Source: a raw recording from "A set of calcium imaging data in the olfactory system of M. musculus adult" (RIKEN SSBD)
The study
In vivo two-photon GCaMP imaging of the adult mouse olfactory system, covering sensory neuron cell bodies, their axon terminals in glomeruli, and mitral/tufted cells. Activity is compared during nasal airflow (natural breathing, artificial sniffing or continuous flow) and during odors at several dilutions.

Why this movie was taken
It is one trial of many. A tracheotomized living mouse expresses GCaMP3 (brighter when calcium rises) in mitral/tufted cells, inferred to be dendrites in glomeruli. Odor is butyric acid 1:100 (inferred from the label) for 12 s; artificial sniffing has one cycle per 0.6 s (inferred). Onset near 55 s is only inferred from other trials in the series; no stimulus or breathing trace exists. Both panels show the same 199 x 24 µm strip, 0.66 µm per displayed pixel (enlarged 3x). Top: fluorescence, gray, lightly smoothed. Bottom: dF/F against the 48-53 s mean, blurred 4 µm: black no change, red +30%, yellow +80%, white +150% or more, blue -25%, cyan -50%. Each of 270 frames averages 3 scans, 0.104 s apart, covering 48.0-75.9 s of an 81 s recording. Motion and bleaching are uncorrected; detector offset is not subtracted. The recording was not chosen for its content and may be uneventful.

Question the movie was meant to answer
Does mitral/tufted calcium change around the odor period, where and when, and does any signal follow the sniff cycle?

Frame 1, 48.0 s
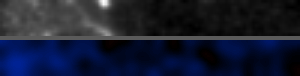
The strip most likely crosses the glomerular layer of the olfactory bulb, where sensory axons carrying one receptor type release glutamate onto the apical tufts of mitral and tufted cells. Calcium enters those dendrites through synaptic receptors and voltage-gated channels, so GCaMP3 reports excitation, blurred by the sensor's slow kinetics. Periglomerular and short-axon cells, unlabelled here, would restrain both the axon terminals and the tufts. Artificial sniffing draws air through the nose independently of the animal's own breathing, and airflow alone can drive some sensory neurons. The trial therefore asks what butyric acid adds to any airflow-driven activity.

GCaMP3-expressing neuropil fills roughly 70 µm at one end, a plausible cut through part of a glomerulus. A brighter oblique process at its border is probably a dendrite, and the compact bright profile nearby could be a thick dendrite in cross-section or part of a small cell body. The remaining tissue is dim, with little labelled dendrite in this plane.

The tufts are in their pre-odor state: calcium is near baseline, with the neuropil slightly below its 48–53 s mean, most clearly at its outer end. That dip could be a trough between sniffs, spontaneous fluctuation or noise; one frame cannot separate them.

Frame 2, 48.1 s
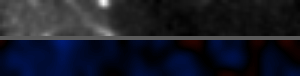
The tufts remain at rest, with no calcium event resolved over this tenth of a second. GCaMP3 signal in the glomerular neuropil is still slightly below its pre-odor mean, and the dip at its outer end has become shallower. Patches of the dim, sparsely labelled tissue shift by a similar amount in both directions, so photon noise could explain the change. A small recovery of dendritic calcium after a trough between sniffs is also possible, but the interval covers only about a sixth of the inferred 0.6 s cycle. GCaMP3 also decays over hundreds of milliseconds, so sniff-locked input would have to show as a repeated ripple across several cycles.

The oblique process can now be followed more continuously along the edge of the neuropil, which favours a dendrite. Its clearer outline without a matching dF/F increase probably reflects noise or slight tissue movement, rather than activation.

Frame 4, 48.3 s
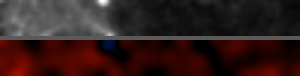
The mitral/tufted tufts probably took up calcium over these 0.2 s, well before the inferred odor onset. GCaMP3 signal in the glomerular neuropil climbs from about 5% below its pre-odor mean, through a patchy state just above baseline, to about 9% above it. The rise is broad and strongest at the outer end, as expected if many tufts share input from the same sensory axons. An inhalation that excites airflow-sensitive sensory neurons could produce it, which would make the earlier dip a trough between sniffs; spontaneous glomerular bursting would look similar. Only a repeat about every 0.6 s would favour sniffing.

Tissue movement is a real alternative. The compact bright profile slips slightly less than 1 µm out of the strip, so its apparent loss of signal is probably displacement rather than falling calcium. The sparsely labelled tissue also brightens, more weakly, which could reflect a focal shift, out-of-focus dendrites or weak shared activity.

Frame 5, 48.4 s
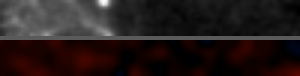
The glomerular tufts begin to lose the calcium they gained, at a speed that GCaMP3 can report. Signal across the neuropil falls within about 0.1 s from roughly 9% to 5% above its pre-odor mean, so a little under half of the rise above the mean is gone. Dendrites clear calcium by pumping and buffering it, and the sensor follows with a decay of about 0.2 s in beating heart cells (PMC4630588), so calcium clearance after a brief input could account for a fall of this size.

The compact bright profile returns by slightly less than 1 µm to its usual position and its apparent loss disappears, while the sparsely labelled tissue dims too. That profile was displaced, but a sideways slip this small would hardly change a broad, smooth neuropil; a shift in depth could, and cannot be measured here. Dip, rise and partial fall span roughly 0.4 s, less than one inferred sniff cycle, so rhythmic input remains untested.

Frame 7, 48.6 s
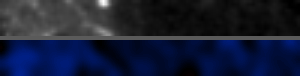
The glomerular tufts swing down to a second low, as expected if airflow-driven input wanes and their calcium is cleared. GCaMP3 signal in the neuropil passes from about 5% above its pre-odor mean, through a slightly negative state, to about 9% below it, and to about 11% below toward the outer end. The sparsely labelled tissue dims in step but less, to about 5% below its mean, which fits out-of-focus dendrites sharing the input.

The compact bright profile keeps its signal and its position to within a fraction of a micrometre, so sideways movement does not explain this dip. A small change in focus could still dim fine neuropil while sparing a thick, bright structure. The low comes about 0.6 s after the first, matching the inferred sniff period. One interval cannot establish a rhythm, and airflow could also move the bulb periodically. Active inhibition of the tufts is not established.

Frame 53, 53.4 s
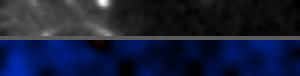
The glomerular tufts remain in their pre-odor state, but their calcium rises and falls with a regular rhythm rather than at random. Over the eight cycles since the last note, GCaMP3 signal in the neuropil repeats every 0.60 s, swinging about 8% either side of its pre-odor mean with no trend. That is the inferred sniff period. In anesthetized mice breathing without added odor, most sensory axon glomeruli and many tufted cells follow the sniff in this way (PMC7378796), so airflow-driven glutamate release is the likely cause.

The sparsely labelled tissue rises and falls in step, about two thirds as strongly in percentage terms. This argues against input confined to this glomerulus and fits out-of-focus dendrites that also receive airflow-driven input. The compact bright profile shows no matching rhythm in position or clear rhythm in brightness, which weakens sideways movement as the source. A cyclic focal shift cannot be excluded without a structural marker.

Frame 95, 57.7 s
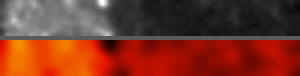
The mitral/tufted tufts have switched into an excited state, with raised calcium and a sniff-paced ripple on top. After three more weak cycles, GCaMP3 signal in the glomerular neuropil jumps from 8% to 58% above its pre-odor mean between 55.2 and 55.5 s, close to the inferred odor onset. Butyric acid probably caused this by driving sensory axons to release glutamate onto the tufts with each sniff. By 57.7 s the signal swings between about 53% and 18% above its mean, so calcium does not fully clear between sniffs.

The sparsely labelled tissue joins more slowly. It gains about 18% with the first sniff, part of which could be light scattered from the neuropil, and reaches 35–40% only from the second sniff, about 0.8 s later. It then peaks about 0.1 s after the neuropil, whereas the two were in step before odor. A delay of nearly a whole sniff fits other dendrites with weaker or later drive and argues against one uniform brightness or focus change. The compact profile brightens only slightly, where display saturation and light from neighbouring neuropil prevent a reading of its own calcium.

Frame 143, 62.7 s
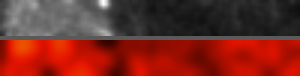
The tufts are still excited, but their response has weakened over these 5 s. The cycle-averaged GCaMP3 signal in the glomerular neuropil has fallen by about a third, to roughly 24% above its pre-odor mean, and it now cycles between about 10% and 40%. Sensory neuron adaptation or growing inhibition by bulbar interneurons could cause this; mitral cells imaged in another study lost about half of their mean response by 15 s of steady odor (PMC5719977). Bleaching or focal drift may contribute.

The neuropil falls, rebounds within 0.2–0.3 s and is dimming again, so sniff-paced modulation persists. The swing is roughly twice its pre-odor size although mean brightness is only modestly higher. Odor has therefore probably strengthened the input in each sniff, rather than merely raising the level on which an unchanged proportional ripple sits. A fixed cyclic focal shift would have scaled only with brightness.

The sparsely labelled tissue still reaches its low and peak about 0.1 s after the neuropil, which supports differently timed input to other dendrites. The tissue jolts by about 1 µm for a single frame near 62.7 s, but the neuropil was already rising before it.

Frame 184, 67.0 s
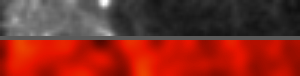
The mitral/tufted tufts are still excited about 12 s after the inferred onset, near the expected end of odor, with no sign yet of their calcium returning to baseline. GCaMP3 signal in the glomerular neuropil cycles between about 8% and 40% above its pre-odor mean, and its cycle average has stayed near 22–25% since 62.7 s. The earlier decline has levelled off, so sensory drive has probably settled to a nearly steady level, with little further adaptation.

The two regions' timing separates clearly. The neuropil brightens from about 17% to 36% within 0.1 s while the sparsely labelled tissue stays near its low, then dims as that tissue rises. A shared focal shift explains this poorly; later input to other dendrites fits better. In anesthetized mice, mitral cells depolarize later in the sniff than tufted cells (PMC7378796), so the lag could also reflect different cell classes, which cannot be told apart here. The late rise is strongest in a faint band just beyond the glomerular border, possibly a dendrite serving another glomerulus.

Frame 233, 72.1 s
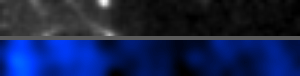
The mitral/tufted tufts have left the odor-excited state and dropped below their pre-odor level, so their calcium is probably now lower than before odor. Their last odor peak comes at 66.9 s, and the next sniff brings none. GCaMP3 signal in the glomerular neuropil falls through its pre-odor mean by 67.3 s, reaches about 19% below it by 68 s, and stays about 20% below, or 25% at the outer end, through 72.1 s. That is deeper than the pre-odor troughs. The sparsely labelled tissue makes one more hump of about 17% near 67.6 s, then sinks to near baseline over a few seconds with little undershoot.

The neuropil's ripple collapses at the same time, from about 33 percentage points to about 2, while the neighbouring tissue keeps a 0.6 s ripple of 7–10. Sniffing therefore probably continues but no longer excites these tufts. Adapted sensory neurons that ignore plain airflow would explain both changes, because the pre-odor mean already included airflow-driven calcium; 30 s of odor can reduce later glomerular responses by peripheral adaptation (PMC4585128). Interneuron inhibition could do the same. Cyclic movement of the tissue explains a selective loss of ripple poorly.

Thin dendritic processes stand out against the dimmer neuropil and the compact profile dims only slightly, which argues against uniform signal loss.

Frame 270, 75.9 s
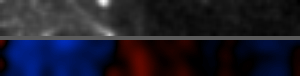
The mitral/tufted tufts are partly recovering from their post-odor undershoot, but their calcium probably has not returned to its pre-odor level. From about 73 s their sniff-paced ripple regrows, reaching 6–9 percentage points. GCaMP3 signal in the glomerular neuropil now cycles from about 18% to 10% below its pre-odor mean, compared with a nearly flat 20% below about 4 s earlier. The cycle peaks recover more than the lows, which suggests that airflow-driven input is returning. Recovering sensory neurons or fading interneuron inhibition could explain this. Bleaching alone would not brighten the tissue, though it may contribute to the remaining deficit.

The faint band just beyond the border now brightens together with the neuropil, without the clear lag seen during odor, and reaches about 8% above its mean. This probable neighbouring dendrite therefore shows no matching undershoot.

The compact profile slips outward by about 1 µm just before the last rise, and the tissue jolts more strongly for one frame near 73.7 s. These movements may distort single frames, but they do not account for the gradual regrowth of the neuropil's ripple.

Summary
Mitral and tufted cells receive glutamate from sensory axons in their glomerular tufts, and GCaMP3 reports the resulting dendritic calcium. Before odor the tufts stay at baseline with a regular 0.60 s ripple of about 17 percentage points, probably driven by airflow. At 55.2–55.5 s the glomerular neuropil jumps to 58% above its pre-odor mean. Its swing then doubles to about 33 points, and calcium does not fully clear between sniffs, so repeated inputs sustain a plateau. The cycle average falls from about 40% to 24% by 62–63 s and then holds. The sparsely labelled tissue outside the glomerulus responds less and mainly from the second sniff, about 0.8 s later. After a last peak at 66.9 s the neuropil crosses baseline by 67.3 s and settles about 20% below it, with its ripple almost abolished, while the neighbouring tissue makes one more hump and keeps rippling. From about 73 s the neuropil's ripple regrows and the deficit begins to shrink. Adapted sensory neurons or interneuron inhibition could explain the undershoot; neither was imaged.

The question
The movie answers most of this. Mitral/tufted calcium rises in the glomerular neuropil at 55.2–55.3 s and ends near 67 s, matching the inferred onset and 12 s duration; the surrounding tissue follows later and more weakly, and falls to near baseline from about 67.8 s. The neuropil then undershoots until the end. Three other butyric acid trials at the same site show the same onset, delay, decline, undershoot and loss of ripple, which makes drift or bleaching unlikely as the main cause. The signal repeats every 0.60 s before and during odor, and in the neighbouring tissue after it, matching the inferred sniff period. Sniff-following is therefore very likely. It is not proven, because there is no airflow trace and depth movement is uncorrected, but sideways movement before odor did not follow the rhythm. Without a blank or another odor, odor specificity is not established.

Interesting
1. After odor the neuropil loses its tonic signal and its sniff ripple together, whereas neighbouring tissue keeps its ripple and shows little undershoot. If the pre-odor level already included airflow-driven calcium, losing that input could produce the undershoot without any active inhibition. Peripheral adaptation after long odor exposure is known (PMC4585128), and adaptation within the bulb is also reported (PMC8474650). I am confident of the difference, less of its cause. Imaging the sensory axon terminals, and blocking GABA receptors, would separate these.

2. The neuropil and the sparsely labelled tissue ripple in step before odor, but the tissue peaks about 0.1 s later during odor, and they are close to in step again late in the recording. Odor probably changes the timing of input within the sniff differently for neighbouring dendrites. Confidence is moderate: the lag is about one frame, but it holds across the odor period and in the other trials. Faster imaging with an airflow trace would test it.

3. The neuropil response declines for about 7 s and then levels off. Mitral cells in another study also adapted to a lower, stable response (PMC5719977). In the faint band sampled by the kymograph the response dips near 62–63 s and then partly recovers, but this dip and recovery do not repeat consistently in the other trials, so they may be a fluctuation or movement. Repeated trials with measured odor concentration would distinguish adaptation from uneven delivery.

